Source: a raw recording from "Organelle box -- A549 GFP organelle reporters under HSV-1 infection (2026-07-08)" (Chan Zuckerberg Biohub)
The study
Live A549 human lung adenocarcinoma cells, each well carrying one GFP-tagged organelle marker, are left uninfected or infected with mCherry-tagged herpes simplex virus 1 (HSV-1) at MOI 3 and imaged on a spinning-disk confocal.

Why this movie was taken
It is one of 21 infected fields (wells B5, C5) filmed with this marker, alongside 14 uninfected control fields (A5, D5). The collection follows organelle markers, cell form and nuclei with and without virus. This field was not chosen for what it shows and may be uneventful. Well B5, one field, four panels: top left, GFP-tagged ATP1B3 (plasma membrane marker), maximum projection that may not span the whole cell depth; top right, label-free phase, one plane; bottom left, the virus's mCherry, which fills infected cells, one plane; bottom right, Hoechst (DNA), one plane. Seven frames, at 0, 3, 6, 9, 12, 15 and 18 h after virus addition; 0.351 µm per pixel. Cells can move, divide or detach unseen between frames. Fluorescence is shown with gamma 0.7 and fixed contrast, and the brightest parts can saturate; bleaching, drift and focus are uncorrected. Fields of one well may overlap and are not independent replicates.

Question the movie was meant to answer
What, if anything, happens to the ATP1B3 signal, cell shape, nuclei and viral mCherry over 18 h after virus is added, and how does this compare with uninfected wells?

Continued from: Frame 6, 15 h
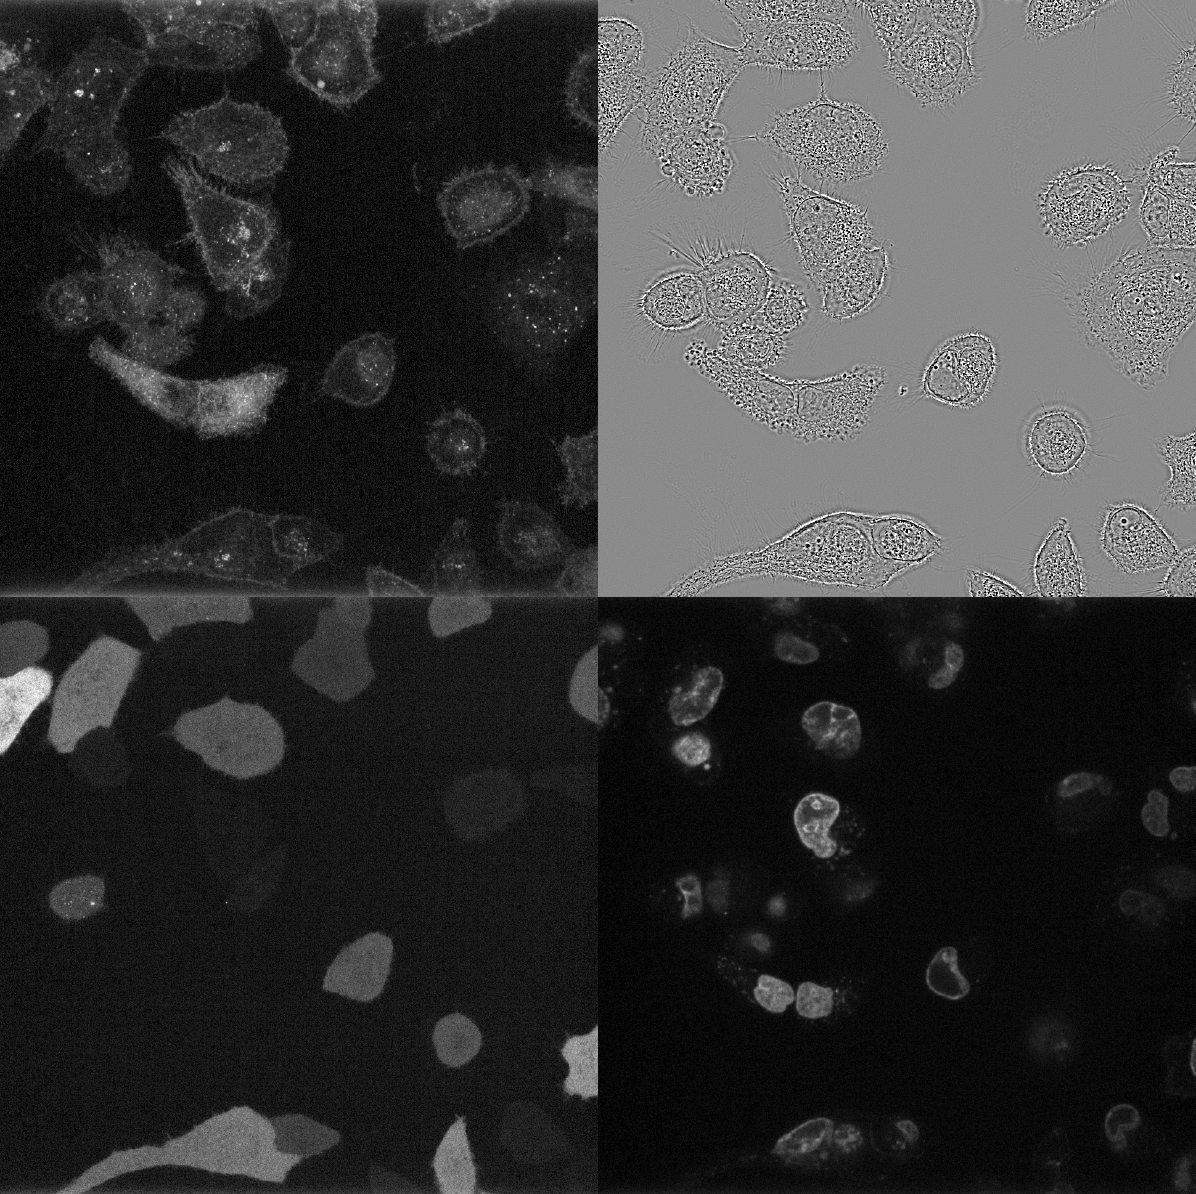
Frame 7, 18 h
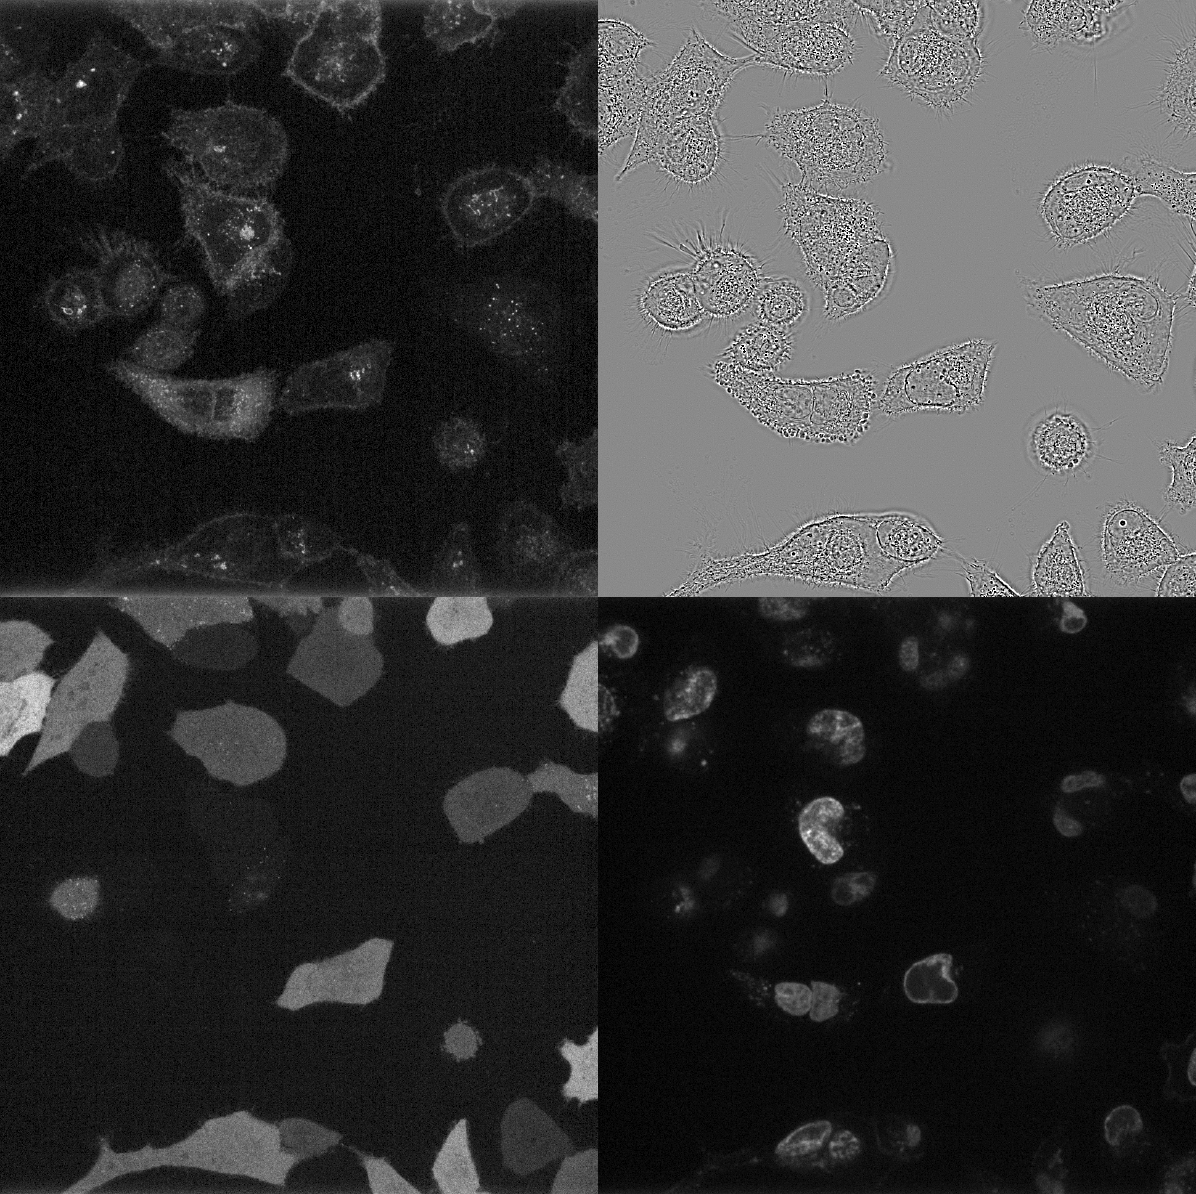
Infection is maturing in the late starters, without visible lysis. The oval cell that was only faintly mCherry-positive at 15 h is now clearly positive, as is its neighbour. Two chromatin caps flank its Hoechst-poor centre, over which ATP1B3 puncta cluster. One nucleus split by an expanding replication compartment would explain this, but so would two nuclei: the small round cell that touched it at 12 h has not been separately visible since. Golgi or endosomal membrane may have gathered between them.

The formerly isolated positive cell has flattened and reached the ATP1B3-rich daughters, while its nucleus remains a thin chromatin rim. Infected cells can therefore still respread and move, so rounding isn't a one-way step here. The daughters keep filled nuclei and remain mCherry-negative. In contrast, the lone rounded positive cell has a smaller, spiky mCherry profile, consistent with further contraction or blebbing, though focus may contribute.

The clustered cells have rounded further apart. One is strongly positive and two more have just risen above background, so some rounding preceded visible reporter in cells that were probably infected. Uninfected D5 cells instead spread into a nearly continuous sheet, so retraction is linked to the infected wells. ATP1B3 persists at many cell edges, but its mean has fallen to about a quarter of the start; D5 cells keep at least about 85%, so bleaching is at most a small part.

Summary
HSV-1 must deliver its genome, express its genes and then rebuild the nucleus and membranes for virion production. These A549 cells ran that programme asynchronously. mCherry was absent at 0–3 h, just detectable in about three cells at 6 h, strong in at least five by 9 h, and present in most cells in view by 18 h, probably through staggered onset, although the latest could be second-round infections. Most cells were spread and motile at first, and several had contracted by 6 h. Contraction did not track the reporter: the large binucleate cell shrank, respread and stayed mCherry-negative to 18 h. Several positive cells developed marginated or broken-up chromatin from 12 h, probably because viral replication compartments expanded. One mCherry-negative cell apparently divided by 12 h. A spread cell and one of two apposed neighbours came to share even mCherry by 9 h, possibly by fusion. The island separated, but at least one infected cell later respread. ATP1B3 (the pump's β3 subunit) remained at many surfaces while its diffuse signal fell and puncta beside nuclei stood out. No lysis was evident.

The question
The movie, set beside two uninfected D5 fields, answers much of it. mCherry is clear: about 4% of cell-covered area at 6 h, 16% at 9 h and 59% at 18 h; D5 stays at background. Nuclear change is clear at 15–18 h, when several positive cells have chromatin rims, bands or strands; D5 nuclei stay filled and mitoses continue. Cells contract and separate from 6 h, whereas D5 cells multiply and spread to near confluence, so retraction goes with the infected wells even where mCherry is not yet visible. Mean ATP1B3 falls to about a quarter by 18 h, as in two other infected fields (B5, C5), but to no less than about 85% in D5. Bleaching is therefore not the main cause; host shutoff, degradation and trafficking remain unseparated. The brightest puncta hold their level from 9 h while the diffuse signal falls, so part of the punctate look is loss around them. The A5 field checked showed no in-focus cell layer, and few fields were compared.

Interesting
1. ATP1B3 clusters sit in nuclear hollows: beside the curved nucleus in the island, at the respread cell's notch, and between the oval cell's two caps at 18 h. The curved nucleus was already indented by 3–6 h, long before its cell turned faintly mCherry-positive at 15 h. A Golgi or endosomal hub may indent the nucleus, so not every Hoechst-poor gap need be a replication compartment. Moderately sure of the association, unsure of cause. Test with ICP8, Golgi and lamin labels in z-stacks.

2. Four clustered cells round up; by 18 h one is strongly mCherry-positive and two only just above background. Delayed reporter in infected cells is the simplest reading; secreted signals or lost mechanical support could add to it. Sure of the lag, unsure why. Test with ICP4 staining, UV-inactivated virus and conditioned medium.

3. The dividing cell's ATP1B3 rose by 9 h and stayed high in its mCherry-negative daughters, while their former neighbour lost ATP1B3 and became strongly positive. In other work, cells late in the cycle started HSV-1 expression less often, and about 70% of infected cells that divided made no further reporter (PMC5676043), so cell-cycle position may explain this better than ATP1B3 level. Speculative from one family. Test by tracking cell cycle and counting incoming genomes.

